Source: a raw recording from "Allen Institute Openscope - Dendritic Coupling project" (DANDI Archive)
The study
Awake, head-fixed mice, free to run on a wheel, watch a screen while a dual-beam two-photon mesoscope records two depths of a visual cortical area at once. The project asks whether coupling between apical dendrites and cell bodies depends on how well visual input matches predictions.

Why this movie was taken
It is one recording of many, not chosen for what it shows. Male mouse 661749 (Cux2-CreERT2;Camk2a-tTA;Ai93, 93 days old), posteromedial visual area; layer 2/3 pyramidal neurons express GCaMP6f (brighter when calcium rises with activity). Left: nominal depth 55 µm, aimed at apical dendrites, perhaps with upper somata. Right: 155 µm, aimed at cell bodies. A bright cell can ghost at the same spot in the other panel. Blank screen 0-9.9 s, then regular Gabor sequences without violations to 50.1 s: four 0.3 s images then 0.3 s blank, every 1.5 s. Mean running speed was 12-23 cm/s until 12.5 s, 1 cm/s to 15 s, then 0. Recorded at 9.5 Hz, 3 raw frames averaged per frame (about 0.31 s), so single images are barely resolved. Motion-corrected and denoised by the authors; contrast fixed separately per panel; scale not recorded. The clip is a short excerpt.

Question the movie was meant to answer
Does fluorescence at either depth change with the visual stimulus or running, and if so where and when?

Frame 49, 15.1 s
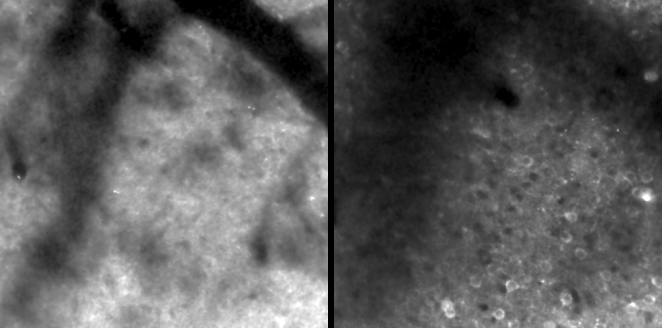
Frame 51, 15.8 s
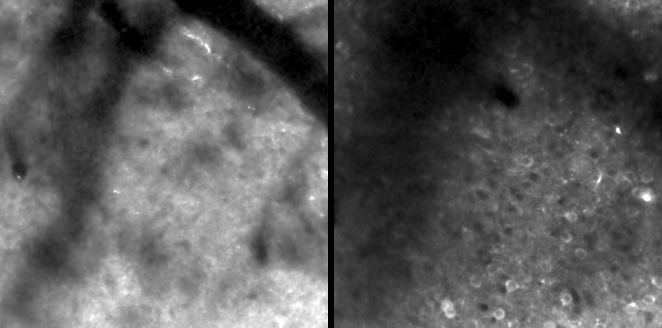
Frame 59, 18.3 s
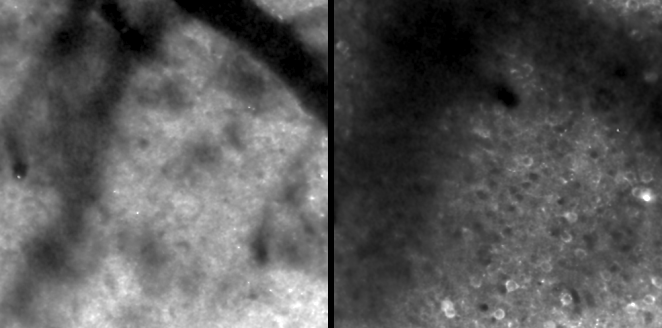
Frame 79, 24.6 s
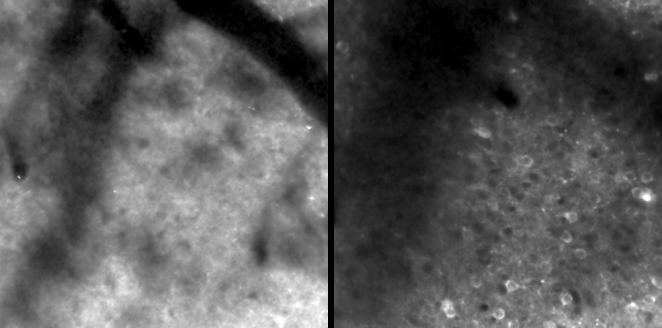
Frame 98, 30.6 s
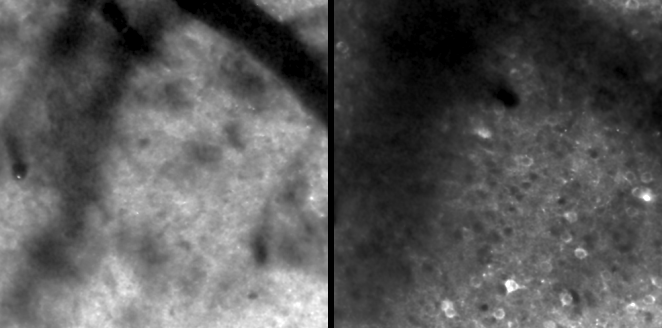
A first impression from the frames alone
One neuron rises just after some sequence onsets at rest, with successes and failures under nominally regular input. Seen: large rises follow the onsets at about 14.4, 20.4, 23.4, 35.4, 38.4, 42.9 and 44.4 s, most other onsets evoke none, and the cell stays dark during the two full sequences shown while running. The neuropil and most cells show no such rhythm at rest. Inference: the neuron may be driven by the first image or two but often stays below spike threshold, or its gain may follow slow state changes, since responses come in loose clusters. If pupil, eye position or apical input predicts success, this would be a useful test cell for coupling.

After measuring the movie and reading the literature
One cell answers some picture-sequence onsets at rest
In one 50-second clip, one nerve cell of a resting mouse brightened strongly just after 7 of 23 picture-sequence onsets, but whether the missed sequences showed the cell the same picture could not be checked.

First, what could not be tested. Whether hits and misses follow the content of each sequence needs the stimulus table, and whether they follow arousal or gaze needs pupil and eye data. Neither was available, so the cause of the misses stays open.

What is seen is one layer 2/3 cell body at the lateral edge of the deep plane, in the shade of a surface vessel, in one 50 s clip. Rises above 90 raw units follow 7 of 23 resting sequence onsets, the seven the first reader listed; three smaller rises make 10 of 23. Locking peaks at 1.50 s, power 0.61 against at most 0.385 at other periods, and the seven large steps are tightly phased (R = 0.92, p = 0.0003-0.0006). At low step thresholds of 20 and 40 units it weakens to p = 0.07 and 0.05. It is the most strongly locked of 33 spots, p about 0.013 after correction. Movement (at most 0.06 px), saturation and shared neuropil do not explain it. Frame averaging blurs timing to about one image but has no 1.5 s period.

The interpretation is weaker in three ways. 'Regular' does not imply identical: in the predecessor study each sequence drew its mean orientation from four values, and an orientation-selective cell would then answer a quarter to a half. The 7 of 23 fits, but its interval of 13-53% fits much else. The record does not define 'fixed'.

Slow gating is not supported. Hits are not clustered, and response size is unrelated to baseline, preceding neuropil or time, with low power. The silence during running means little: a cell with this hit rate would miss two sequences by chance with probability 0.32-0.48. The faint shallow signal at the same spot looks like a slow ghost of this cell and should not be read as apical drive.

The effect did not repeat. In a Gabor session 8 days earlier, a cell 1.4 px from the registered position showed no rhythm over about 17 s of rest, and its largest rise came in a running bin. Patch positions changed between sessions in the predecessor design and the depth differs by 10 um, so this does not refute a visual response.

Onset-locked spots occur in one other mouse (5 of 33 in 690226) but not in 635489 (0 of 12), against 1 of 44 on a sham grid. The nearest work opened, PMC10860604 for the stimulus and PMC10849505 for element-selective layer 2/3 cells, together with a survey that uses a 25% reliability threshold (PMC8285106), makes this an ordinary kind of response. Only the individual case is new.

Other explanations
(1) Same input, true success and failure by threshold or noise: ~30% as the main cause. For: graded amplitudes. Cannot be separated from (main) without stimulus identity. (2) Slow state gating: ~10%. For: first transient after the stop. Against: no clustering; response size unrelated to baseline (rho 0.00), prior left neuropil (0.13), prior right neuropil (0.25) or time (-0.13), all p>0.25 with n = 23, so only strong effects are excluded; the running silence is compatible with chance (p 0.32-0.48 for two sequences, 0.18-0.34 for three); the probable same cell rose in a running bin in rec_15985210. (3) Adaptation: ~5%. Correlation with previous response -0.30, p = 0.16; alternation p = 0.08; decay of the previous transient biases it. (4) Chance locking in a spontaneously active cell found by search: ~5-10%. (5) Movement, crosstalk or denoising as the cause of the rises: <2%. The reverse ghost exists: the left panel at the same spot has gain about 0.06 and matches the cell smoothed with a Gaussian SD of 6 frames (r = 0.96), probably crosstalk slowed by denoising, so it is not evidence of apical input.

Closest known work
Nearest: PMC10860604 (passages opened), same sequence structure and same two compartments, other recordings, focused on violations; it states that mean orientation changes from sequence to sequence. PMC10192216 (passages opened): its dataset paper, with four counterbalanced mean orientations. PMC10849505 (passages opened): layer 2/3 neurons selective for single elements of a four-image sequence, more cells active near onset after training; V1 and gratings rather than PM and Gabors. PMC8967903 (passages opened): many PM neurons fall with running during stimuli. PMC8285106 (passages opened): GCaMP6f survey scoring responsiveness by response reliability with a 25% threshold, so 30-43% is ordinary. PMC8397766 and PMC8397750: abstracts only. Left as new: only this individual cell in PM with its hit/miss list; no new principle.

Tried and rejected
Tissue movement, saturation and shared neuropil rhythm: rejected. Wrong onset times: 0.15 s error leaves 6-7 large hits. Other periods: weaker. Clustering of hits: not found. Dependence on baseline, prior neuropil, time or previous response: not found with n = 23, low power. Running suppression: not testable with two to three sequences. Shallow signal at this spot: unusable, a slow ghost. Same cell in a second Gabor session: no repeated rhythm. Positive control: the automated scan picks the target as its strongest case in the main movie.
Data handling: averaging 3 raw frames (0.31 s) limits timing to about one image, so image 1 and early image 2 are not cleanly separated, and denoising may smooth kinetics; neither has a 1.5 s period, and both would act on neighbouring cells too. Picking a 50 s excerpt and one cell out of many can exaggerate locking; Bonferroni over 33 spots covers the second only.

